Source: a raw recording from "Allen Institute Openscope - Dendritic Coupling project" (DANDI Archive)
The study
Awake head-fixed mice, free to run on a wheel, watch Gabor-patch sequences and natural movies whose learned patterns are violated in later sessions. A dual-beam two-photon mesoscope records two depths of visual cortex at once, to test whether coupling between apical dendrites and cell bodies depends on how well visual input matches predictions.

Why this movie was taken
It is one of many recordings, not chosen for what it shows; this session has no reversed movies. Male mouse 635489 (Cux2-CreERT2;Camk2a-tTA;Ai93, 147 days), primary visual cortex, GCaMP6f in layer 2/3 pyramidal neurons (brighter when calcium rises). Left panel: nominal 45 µm, aimed at apical dendrites, may include upper somata. Right: nominal 163 µm, aimed at cell bodies. Bright cells can ghost at the same spot in the other panel. Forward movies: 'flower' 0.7-9.7 s, 'Touch of Evil' 10.7-19.7 s, 'flower' 20.7-29.7 and 30.7-39.8 s, 'Touch of Evil' 40.8-49.8 s, with 1 s blank between. Running speed is 0 throughout. 160 frames over 50.17 s, each averaging 3 raw frames (9.5 Hz), so brief events are blurred. Motion-corrected and denoised by the authors; fixed contrast set separately per panel, gamma 0.7. Scale not recorded; the view may be rotated or mirrored.

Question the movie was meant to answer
What activity, if any, appears in each plane while familiar forward movies play, and are the planes related?

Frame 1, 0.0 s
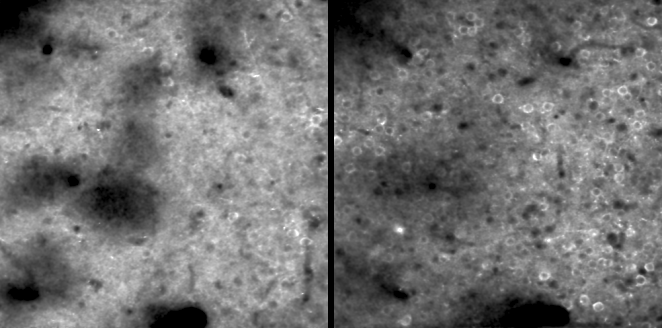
Layer 2/3 pyramidal neurons of primary visual cortex are being sampled at two levels of their input-output path. Their apical dendrites branch in layer 1, where feedback from higher areas is known to arrive, while basal and perisomatic dendrites receive much of the feedforward and local drive. Spiking opens voltage-gated calcium channels, and GCaMP6f brightens as calcium rises; local dendritic calcium entry can do so too. The experiment asks whether tuft and soma activity stay coupled while familiar movies match the animal's predictions.

In the deeper plane, many somata appear as rings because GCaMP stays in the cytoplasm and is largely excluded from the nucleus. The superficial plane is mostly diffuse neuropil, the blended signal of fine processes, with a few short, bright dendrite-like segments and some ringed somata, either upper layer 2 cells or ghosts from the other plane. Blood vessels carry no indicator and leave dark profiles; the largest, at the same edge of both planes, probably belongs to a surface vessel shading tissue below.

The mouse is stationary and the first movie has not begun. Some somata outshine their neighbours, but one frame cannot separate calcium activity from strong expression, so this is a baseline, not evidence of coupling.

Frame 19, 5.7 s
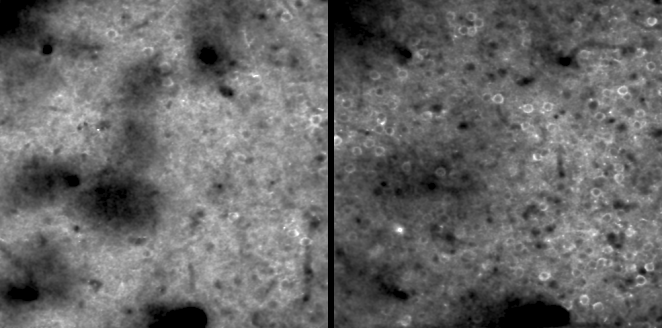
Familiar flower footage, starting at 0.7 s, is accompanied by sparse firing in single neurons rather than a population-wide surge. In the deeper plane, a soma at the field edge flares at 1.3 s, two well-separated somata flare between 2.2 and 3.2 s and fade by about 3.8 s, when another, beside a vessel, brightens and fades by 4.7 s. These are probably short spike bursts: calcium enters with each spike and is cleared within about a second, while most ringed neighbours hold steady, so their brightness is probably resting indicator. Selective drive and strong local inhibition could explain such sparseness.

In the superficial plane, a compact, irregular structure, an upper soma or a thick dendrite, is already rising at 0.3 s, before the clip, stays bright from 0.6 s to about 4.4 s and is nearly gone by 5.7 s. Movie onset alone therefore did not start it, and GCaMP6f decays faster than that, so its input or firing was probably sustained or repeated. No counterpart appears at the same spot below, arguing against a ghost. A ringed edge cell (1.3 to 1.6 s) and a second ringed soma (4.1 s) flare above too. Partial overlap in time with the deep flares is no evidence of coupling.

Both planes end slightly dimmer together, so a small brightness or focal shift is as likely as lower activity.

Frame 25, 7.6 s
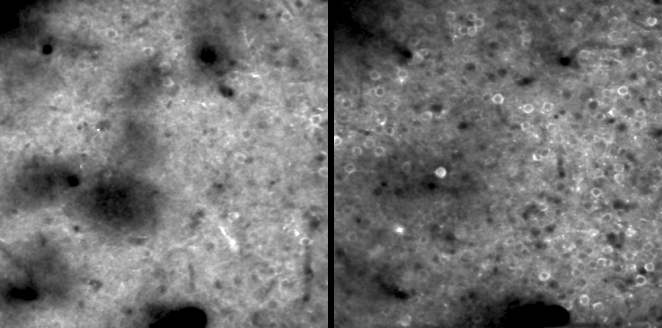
Layer 2/3 stays quiet until about 7.3 s, then a few elements in both planes activate within roughly 0.3 s. In the deeper plane, a faintly ringed soma flares into a filled, bright disc, and a smaller cell near a vessel brightens more weakly. The stronger response is probably a spike burst: channel-driven calcium entry raises GCaMP6f brightness faster than the cell can clear it. A faint spot directly above it is probably its ghost.

In the superficial plane, a tapered, slanting dendrite-like segment, undetectable at 7.3 s, lights along its visible length by 7.6 s. Back-propagating spikes or a local dendritic spike could both do this, and the sampling is too slow to show a direction of spread. Nothing matching appears at the same spot below, so it is unlikely to be a ghost. The flaring soma lies well to the side, so shared timing may reflect common visual drive or chance; this single coincidence does not show that they belong to one neuron. Most other somata hold steady, and a slight brightening of the neuropil is shared by both planes.

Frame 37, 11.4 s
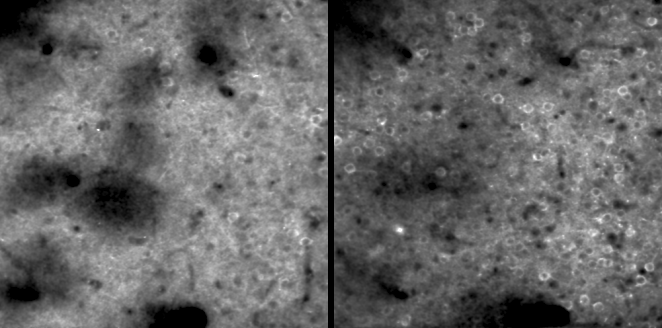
Sparse activity passes from one set of layer 2/3 elements to another, with no common surge as the flower clip ends and Touch of Evil begins. The deep soma that flared earlier keeps brightening to a peak near 7.9 to 8.2 s, probably from continued spiking, then is close to a faint ring by about 9.5 s as calcium is pumped out. The slanting superficial segment is also brightest at 7.6 to 7.9 s, fades by 8.8 s to a weak residue, and keeps that residue to about 10.7 s. Shared onset and overlapping peaks are compatible with one cell, but equally with common drive; the dendrite's lingering signal suggests some further local input or spiking.

Another deep soma flares at 9.5 s, and one near the lower vessel at 10.7 s; each is brief. In the superficial plane, thin processes beside a vessel brighten from about 8.5 s, stay near their peak from 10.1 to 10.7 s, spanning the blank, and fade by 11.4 s. Having begun before the clip ended, this is not simply an offset response. The 10.7 s flare coincides with movie onset, probably too early to be driven by it. The compact bright body in the deep plane does not visibly change in this interval, but its saturated centre would hide a modest transient.

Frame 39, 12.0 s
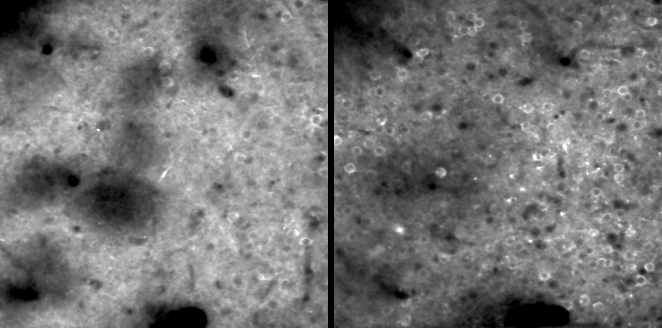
About a second into Touch of Evil, activity becomes broader than the single-cell flares seen so far. In the superficial plane, a short slanting dendrite-like segment beside a vessel shadow brightens at 11.7 s and further at 12.0 s. It lies elsewhere and tilts the other way from the segment that flared near 7.6 s, so it is a different dendrite. Small bright puncta among the deep somata rise with it from 11.7 s; they are probably processes cut in cross-section, and their shared rise suggests one cell, or a few strongly co-driven cells, crossing both planes.

The pair that flared near 7.6 s, during the flower clip, also returns more weakly. The earlier segment reappears as a faint oblique streak at 12.0 s, in the same frame that its partner, a faint deep ring well to the side, partly fills with signal. A repeat makes pure chance less likely, but shared input remains as plausible as one neuron, because nothing visible joins them.

Other deep somata begin to brighten and the surrounding neuropil brightens modestly. The timing suits visual drive, though the neuropil change may include a slight focal or brightness shift.

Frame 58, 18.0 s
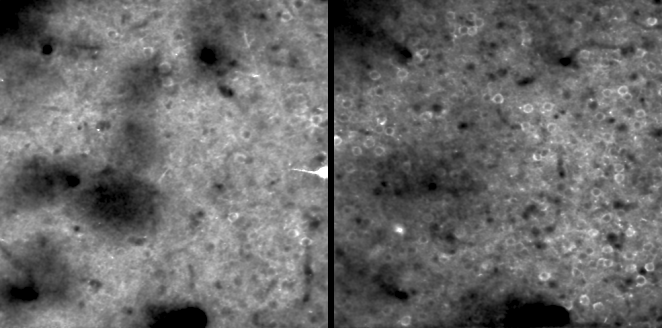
Layer 2/3 continues to fire in single-cell bursts, but one distributed set of processes now activates again. At 16.7 to 17.0 s, many of the deep puncta seen at 12.0 s light up in the same places, together with the short slanting superficial segment, after being dim in between. Such a repeat argues against a focal shift and suggests one neuron's cut dendrites or axon, or a few strongly co-driven cells. The other segment and its deep partner soma, the pair seen near 7.6 s, both stay at baseline, so these are two separate sets.

Elsewhere, deep somata burst in turn: two peak near 12.9 to 13.3 s, including one beside a vessel, another pair brightens near 13.6 to 13.9 s and one flares strongly at 14.2 to 14.5 s. One of the 13.6 s pair fires again, far more strongly, at 16.1 s, and a soma beside the large vessel fires two long bursts, near 13 and 15.5 s. In the superficial plane, a compact body brightens from 12.0 s and fades after 13.3 s, with no match below.

By 17.4 s a superficial cell at the field edge shines brightly, its apparent soma and tapering dendrite together, and it is still bright at 18.0 s, probably a strong burst with calcium entering both. Nothing matches it below, so a ghost is unlikely.

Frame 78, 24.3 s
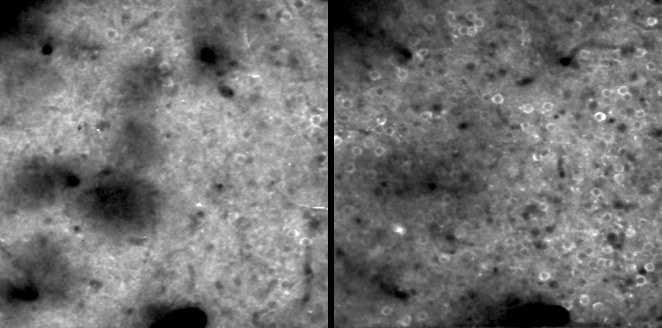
The burst in the superficial edge cell ends and its calcium is cleared. At 18.9 s the cell is dimmer and its soma shows a dark nucleus, which supports calling it an upper layer 2 neuron; the soma and tapering dendrite fade together, still faintly visible at 20.2 s and close to background by 21.1 s. The long tail probably reflects a large calcium load or a few further spikes. The short slanting segment has already returned to baseline, so the two do not share a time course.

Layer 2/3 shows no common surge in the blank or just after the flower clip restarts. From about 23.7 s to 24.3 s, a thin superficial process at the field edge, a small superficial spot and a deep soma far from both brighten together. None has a match in the other plane, so ghosts are unlikely; shared drive or chance explains the timing as well as coupling.

The compact superficial structure active early in the first flower clip stays at baseline through the first 3.6 s of this one, so its activity was not locked reliably to the movie.

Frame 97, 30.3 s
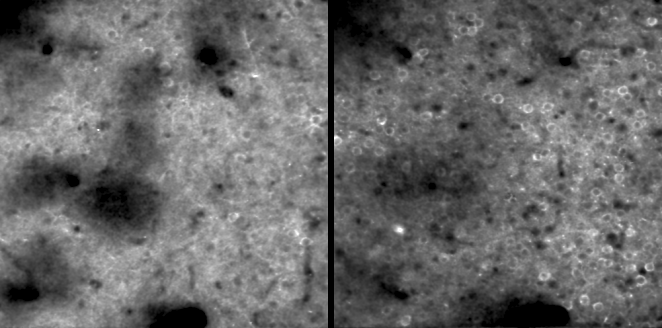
Several distributed sets of layer 2/3 processes fire late in the flower clip, each with its own timing. The tapered segment first seen at 7.6 s refires at 26.2 s, 5.5 s into the clip against 6.9 s in the first showing, and is gone by 27.1 s. Its former partner, the deep soma well to the side, stays at baseline, so this dendrite can be active without that soma: a local event, or simply a different cell.

The other, short slanting segment and its deep puncta light together from 27.8 to 28.7 s and fade by 29.3 s. They were silent at this point in the first flower clip and fired at two different moments of Touch of Evil, so this set shows strong cross-plane linkage but no fixed relation to a scene.

At 28.7 s a small branched superficial dendrite flares, and the rim of the compact bright deep body almost beneath it brightens in the same frames. That body is therefore not inert; one neuron or common drive could explain the match, whose different shapes argue against a ghost. A process at the field edge and long thin deep processes near it also rise, and processes beside a vessel brighten strongly by 28.7 s and weaken into the blank, further evidence against an offset response. Earlier, the deep soma and edge process active at 24.3 s cleared their calcium by about 26 s.

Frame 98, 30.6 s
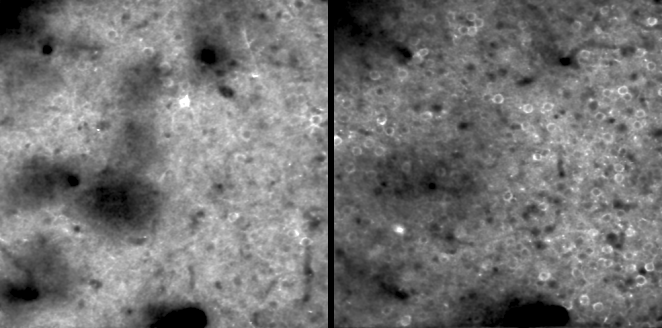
An upper layer 2/3 neuron probably fires a strong spike burst around the end of the blank between the two flower clips. Between 30.3 and 30.6 s, a compact body in the superficial plane goes from barely above the surrounding neuropil to the brightest element there. It sits exactly where the compact structure was active for the first four seconds of the recording, so the same cell has fired again. Its soma-like size and pointed corners, which could be the bases of dendrites, favour a cell body over a cut dendrite. Rapid calcium entry through voltage-gated channels would explain a rise within one frame, though so bright a signal saturates the fixed contrast and hides its true size.

Nothing flares at the same spot in the deeper plane, so a ghost is unlikely. There, one small, distant soma shows its ring slightly more clearly, too weak a change to count as coupled activity.

The clip ended at 29.7 s and the next starts at about 30.7 s, leaving almost no time for a response to its onset. As at the first flower clip, the rise begins at or just before onset, which favours spontaneous, anticipatory or delayed offset firing. Superficial activity therefore need not follow ongoing movie content, and the surrounding neuropil shows no common surge.

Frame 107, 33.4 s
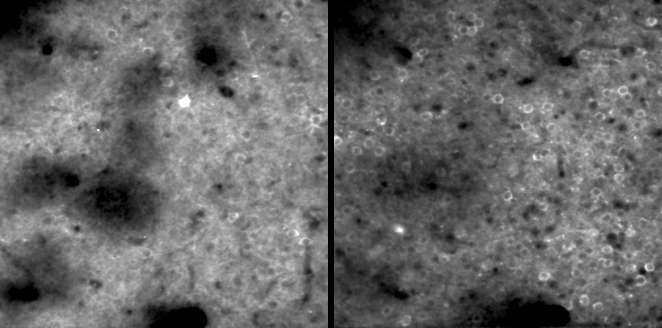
The upper layer 2/3 neuron that fired in the blank fires again, more strongly, after the flower clip restarts. Its calcium falls between 30.9 and 31.6 s, revealing a dark nucleus that confirms a cell body, then climbs again by 31.9 to 32.2 s, when two thin dendrites light up beside it. The dendrites are clearest around 32.5 s and fade by 33.4 s while the soma stays bright, as expected if their high surface-to-volume ratio speeds clearance. Back-propagating spikes could explain the dendritic signal, but synaptic or local dendritic calcium entry remains possible. Activity spanning blank and movie argues against pure onset drive.

A deep soma, a faint ring at 30.6 s, becomes a saturated disc by 31.6 s, probably through a spike burst, and is a ring again by 33.4 s. A weaker body at the same superficial spot rises and fades with it, so this is most likely a ghost, not coupled tuft activity. This is the deep soma that also fired with the upper neuron early in the first flower clip, between about 0.6 and 3.2 s. Since these are two separate cell bodies, their repeated overlap points to common drive by the clip's opening or by cortical state. Neither fired early in the second presentation, so that drive was not reliable.

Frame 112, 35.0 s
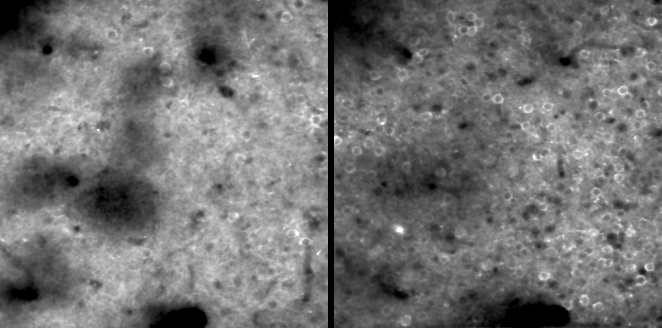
Several layer 2/3 elements fire almost together about 3.4 s into the flower clip, as the upper neuron's burst ends. That soma is still saturated at 33.8 s, loses most of its signal by 34.4 s and has nearly blended into the neuropil by 35.0 s, so its calcium is being cleared without further strong firing.

In the superficial plane, the short branched dendrite that flared at 28.7 s appears faintly at 33.8 s, lights along its branches at 34.1 s and has largely faded by 34.4 s. The compact bright deep body almost beneath it follows the same course: its rim brightens at 33.8 s, most at 34.1 s, and falls by 34.4 s. Its unsaturated rim reports this although the centre cannot. A second joint transient, with a branched shape above and a compact one below, is what a deep cell and its apical dendrite would produce and is hard to explain as a ghost, though co-driven neighbours remain possible. A local dendritic spike or back-propagating spikes could both cause so brief a transient.

Elsewhere in the deeper plane, a soma at the field edge brightens at 33.8 s and other scattered somata flare at 34.1 s and fade within about half a second. Common visual or local drive probably explains this looser synchrony, since no visible process joins them to the dendrite.

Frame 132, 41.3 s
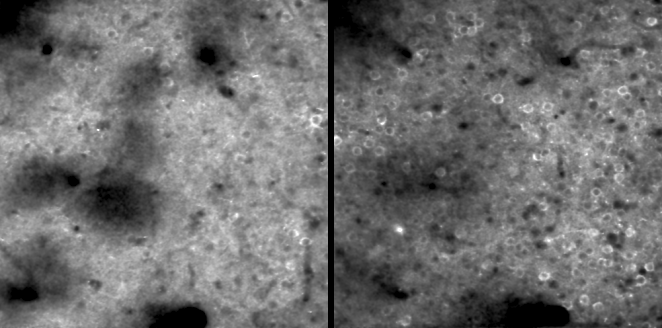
The slanting superficial segment and the deep soma that fired together near 7.6 s fire together again late in this flower clip. The segment is dark at 37.2 s and strongly lit by 37.5 s, with fainter processes extending from it; the soma, a faint ring at 37.2 s, has begun to fill at 37.5 s and is a saturated disc by 37.9 s. Both events fall nearly 7 s into the clip, matching the first presentation, so this pair suggests movie-driven timing. The dendrite is near its peak while the soma is still rising, but thin processes also load faster, so this does not prove that activity starts in the dendrite. The soma fires a smaller second burst at 39.1 s, when the segment shows only a slight rise, and is nearly a ring by 40.4 s.

No visible process joins the two across the gap, and the segment fired without the soma in the second presentation, so shared drive remains as plausible as one neuron.

Elsewhere in the deeper plane, a soma at the field edge fires a saturating burst at 38.5 s and a strongly expressing soma brightens at 39.1 s. Several others flare around the end of the clip and in the blank and have faded by 41.3 s, from spontaneous firing or a response to offset. Touch of Evil's first half second brings no surge.

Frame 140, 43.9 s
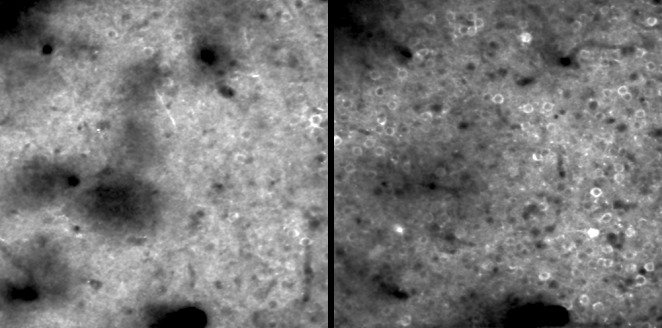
Touch of Evil is now accompanied by a rapid relay of deep somata, each probably firing its own spike burst. A ringed soma brightens by 42.3 s, is bright to 42.6 s, falls by 43.2 s and rises again by 43.9 s, so it fires at least twice. A soma beside the lower vessel flares at 42.3 s and a small neighbour of the relay at 42.6 s; the same two fired 1.6 and 1.9 s into the first showing, the same points in the movie, which suggests visual drive in these cells. Two others peak at 42.9 s and are gone by 43.5 s. By then a different soma is saturated, with a thin neurite-like process leading toward it that was already visible before the burst, while another rises toward 43.9 s.

In the superficial plane, a ringed soma with short processes brightens at 41.7 s and again at 42.9 to 43.2 s, suggesting two bursts. A thin slanting dendrite lights at 43.5 to 43.9 s with no match below; it overlaps the deep bursts, but nothing visible joins it to them.

The deep puncta and short slanting segment seen about 1.3 s into the first showing are absent around that point here. Locking to the movie therefore differs between cells: it is visible in a few, while most fire at different moments in the two showings.

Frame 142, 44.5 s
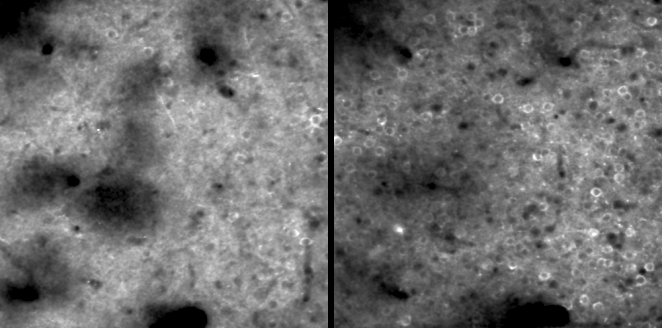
The relay of deep bursts about 3 s into Touch of Evil is ending, as calcium is cleared from several cells without another common surge. The upper deep soma that was rising at 43.9 s loses most of its signal by 44.2 s and is a faint ring by 44.5 s, so it probably fired a short burst and then stopped. The saturated soma fades almost as fast, to a small residue. The strongly ringed soma, already in its second burst at 43.9 s, peaks near 44.2 s and only then dims, so its long activity reflects renewed firing rather than slow clearance.

In the superficial plane, the thin slanting dendrite fades more gradually and remains faintly visible at 44.5 s. Thin dendrites usually clear calcium quickly, so this tail suggests some continued local input or spiking. It outlasts the upper soma's transient, giving no support for pairing them. The superficial neuropil stays steady.

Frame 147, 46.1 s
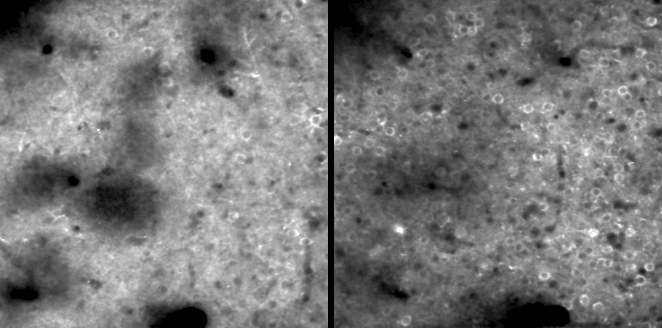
Layer 2/3 enters another cluster of short bursts about 4 s into Touch of Evil, this time in both planes. In the deeper plane, two well-separated somata rise by 44.8 s, peak at 45.1 s and fall sharply by 45.4 s, suggesting brief spiking and prompt calcium clearance. Two small ringed cells and a diffuse soma around the compact bright body light up at 45.1 to 45.4 s. The soma that was saturated at 43.5 s, beside its thin neurite-like process, refires at 45.8 s and is fading by 46.1 s.

In the superficial plane, the branched dendrite that flared at 28.7 and 34.1 s is faintly raised at 44.8 s and lights strongly at 45.1 s with nearby spots, keeping a residue to 46.1 s. The rim of the compact deep body almost beneath it brightens in the same frames, a third joint transient, although here the body's rise is smaller and its neighbours fire too, so local shared drive is a real alternative to one neuron.

Short processes around a ringed soma near the field edge also brighten from 44.8 to 45.1 s, then fade. They have no clear match below, so a ghost is unlikely. By 46.1 s the earlier slanting dendrite has almost faded, while a forked process elsewhere is slightly brighter.

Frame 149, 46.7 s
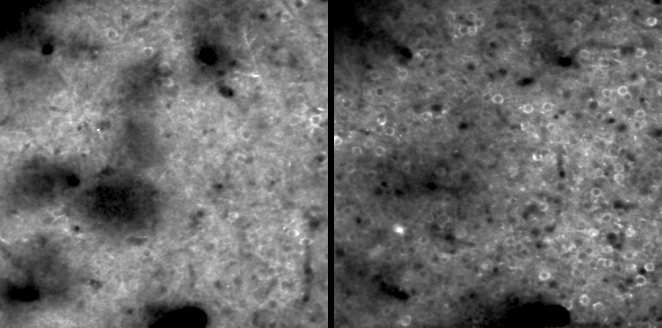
Layer 2/3 goes quieter about 6 s into Touch of Evil, as calcium from the last bursts is cleared and no strong new burst appears in either plane. The deep soma that was saturated at 45.8 s is still bright at 46.1 s, much weaker by 46.4 s and blended with its neighbours by 46.7 s, which fits a brief spike train that stopped. The superficial forked process that was brightening at 46.1 s also fades within this interval, so its activation was short. Their overlapping decay does not link them, since no visible process joins them. The branched process beside the vessel keeps a faint residue.

The superficial neuropil dims broadly by 46.7 s, with a slighter drop in the deeper plane. Less shared activity in many fine axons and dendrites could cause this, but vessel shadows and neuropil darken together, so a small focal or brightness change is equally plausible.

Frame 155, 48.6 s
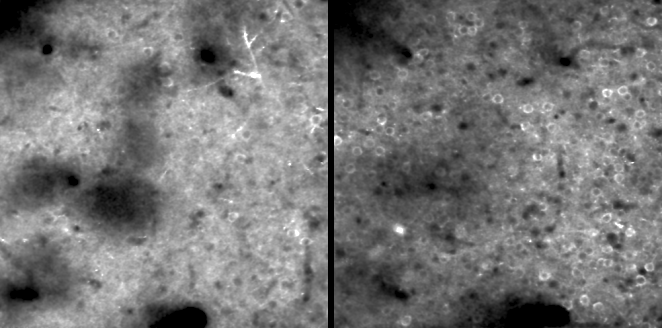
Layer 2/3 leaves its quiet spell, and a superficial dendritic tree becomes strongly active about 7.8 s into Touch of Evil. The processes beside the vessel and a forked branch stand out from the dimmed neuropil at 47.3 s, begin to brighten at about 48.0 to 48.3 s and jump by 48.6 s. They appear to meet at one bright node and rise together, so they probably belong to one neuron; a thinner extension and a separate oblique segment brighten too. Back-propagating spikes or a regenerative dendritic spike could invade several branches this fast, but the frame rate hides the starting point. Nothing similar lights at that spot below, so a ghost is unlikely.

Earlier, the small branched dendrite of the 34.1 and 45.1 s events flares again at 47.6 to 48.0 s and is largely dim by 48.6 s. The compact deep body almost beneath it brightens in the same two frames and fades more slowly, as a thicker compartment should. This is a further joint transient, in keeping with one neuron seen at two depths. A deep soma at the field edge and another deep soma peak at 48.0 s, and a ringed one brightens from 48.3 s. None has a visible link to the large tree, so shared drive remains as plausible as coupling for them.

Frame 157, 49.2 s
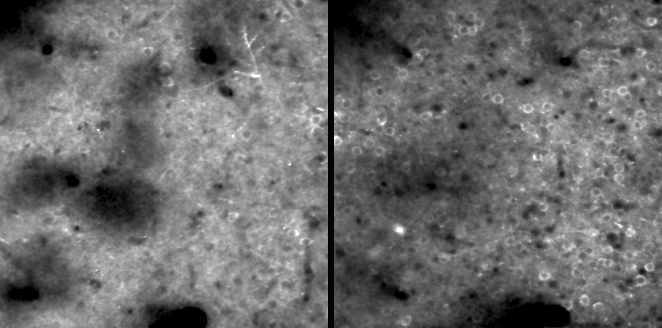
The superficial dendritic tree stops receiving strong calcium entry and clears its load while Touch of Evil is still playing. Its branches dim together from 48.6 to 49.2 s, supporting the view that they belong to one neuron. The thick node stays brightest, as expected if its smaller surface-to-volume ratio slows clearance, though its saturated signal hides the true size of the drop. The separate oblique segment falls almost to background by 49.2 s.

In the deeper plane, a strongly ringed soma and a short bright process far from it also lose signal by 49.2 s, suggesting their activity was brief too. The shared decline partly reflects GCaMP6f decay after bursts that overlapped in time, so it adds no evidence that the dendrite and soma are one cell. A small superficial process flares only at 48.9 s, with no clear match below, so activity remains staggered. No population-wide surge appears as the clip nears its end.

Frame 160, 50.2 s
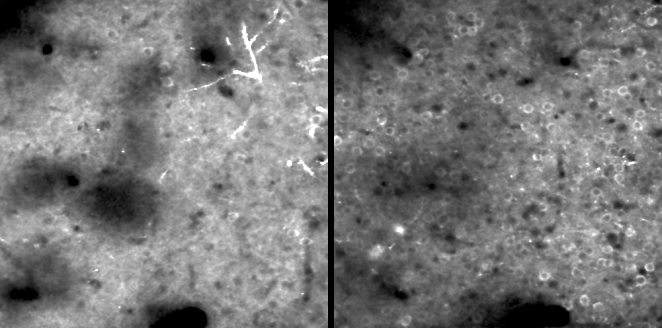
A superficial dendritic network fires again, more strongly than before, as Touch of Evil ends. The tree beside the vessel keeps clearing calcium until 49.5 s, brightens sharply by 49.9 s and saturates along its branches by 50.2 s. Its joined rise again supports one neuron. Separate slanting segments, short processes around the ringed edge cell and a small round spot rise with it, so either one neuron's dendrites cross the plane at many points or several cells are co-driven. Back-propagating spikes or regenerative dendritic spikes fit; no direction of spread is resolved. The short slanting segment and its deep puncta, the set seen at 12.0, 16.7 and 28.4 s, also light again at 49.9 to 50.2 s.

In the deeper plane, a diffuse soma next to the compact bright body fills by 49.9 s and stays bright, while thin beaded processes appear nearby. The compact body and its small branched dendrite show no burst with it, so that pair is separate from this network. The diffuse soma's rise coincides with the tree's, but no visible process joins them and the soma did not rise at 48.6 s, when the tree was strongly active. The clip ends at 49.8 s, within the rise, so late movie drive, offset and spontaneous firing cannot be separated.

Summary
Layer 2/3 pyramidal neurons gather feedback on apical dendrites in layer 1 and local and feedforward input nearer the soma; spikes and local dendritic events admit calcium that GCaMP6f reports. In this stationary mouse, activity was sparse and staggered, with most ringed somata steady and single deep somata flaring for about a second. Three cross-plane sets recurred. A tapered slanting segment and a deep soma fired together at 7.6 and 37.5 s, weakly at 12.0 s, the segment alone at 26.2 s. A short, oppositely slanted segment lit with scattered deep puncta at 12.0, 16.7, 27.8 to 28.7 and 50.2 s. A small branched dendrite flared with the compact bright deep body almost beneath it at 28.7, 34.1, 45.1 and 48.0 s. One upper soma fired from 0.3 to 4.5 s and from 30.6 to 34.4 s; another, at the field edge, burst from 17.4 s. The second Touch of Evil brought relays of deep bursts (42 to 46 s), then a large superficial tree peaking at 48.6 s and reigniting more strongly at 49.9 to 50.2 s. No population-wide surge followed clip onsets or offsets.

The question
Partly answered. Both planes are active: the superficial plane shows dendrite-like segments, branched trees and some somata, the deeper plane mainly brief somatic bursts plus repeating puncta. They are related, but only in particular sets. The short segment and puncta, and the branched dendrite and compact body, rise together repeatedly and far more closely than when their traces are shifted in time; the tapered segment and its deep soma match less completely. No continuous process is seen between planes, so one neuron and shared drive remain possible, and some matches are ghosts (7.9, 31.6 s). Locking to the movie was partial. At least four elements, the upper soma, two deep somata and the tapered segment, fired at similar points in the first and third flower clips, but not in the same way in the second. Sparse responses with stable timing and varying strength are known for natural movies in mouse visual cortex [PMC8397750]. Forward movies alone cannot test prediction effects.

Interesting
First, the compact deep body looks constant only because its centre is saturated; its rim rises with the branched dendrite four times. The same pairing is present in a recording of this field 15 days later. It could be a filled soma or the thick base of an apical dendrite, with the branched dendrite as its tuft. I am fairly sure they are linked and unsure of the anatomy. Nucleus-filled neurons can show abnormal activity [PMC9699699], so its health is open. A z-stack tracing and unsaturated traces would test this.

Second, the tapered segment fired with a deep soma nearly half the field away in two flower clips, and without it in another. If they are one neuron, this is dendritic activity without visible somatic firing; if not, it is co-drive that can fail. In layer 5 of this area, tuft and somatic signals are mostly coupled [PMC6974354]. I am sure of the timing and unsure of the link. Full-session traces and tracing would separate these.

Third, the large superficial tree fired twice within about 1.5 s (48.6, then 49.9 to 50.2 s), the second time with many separate segments. Several of those segments also fire together with it in the later recording, favouring one neuron's tuft over chance. Its soma is unidentified. Faster imaging would show whether the events start in the tuft or the soma.

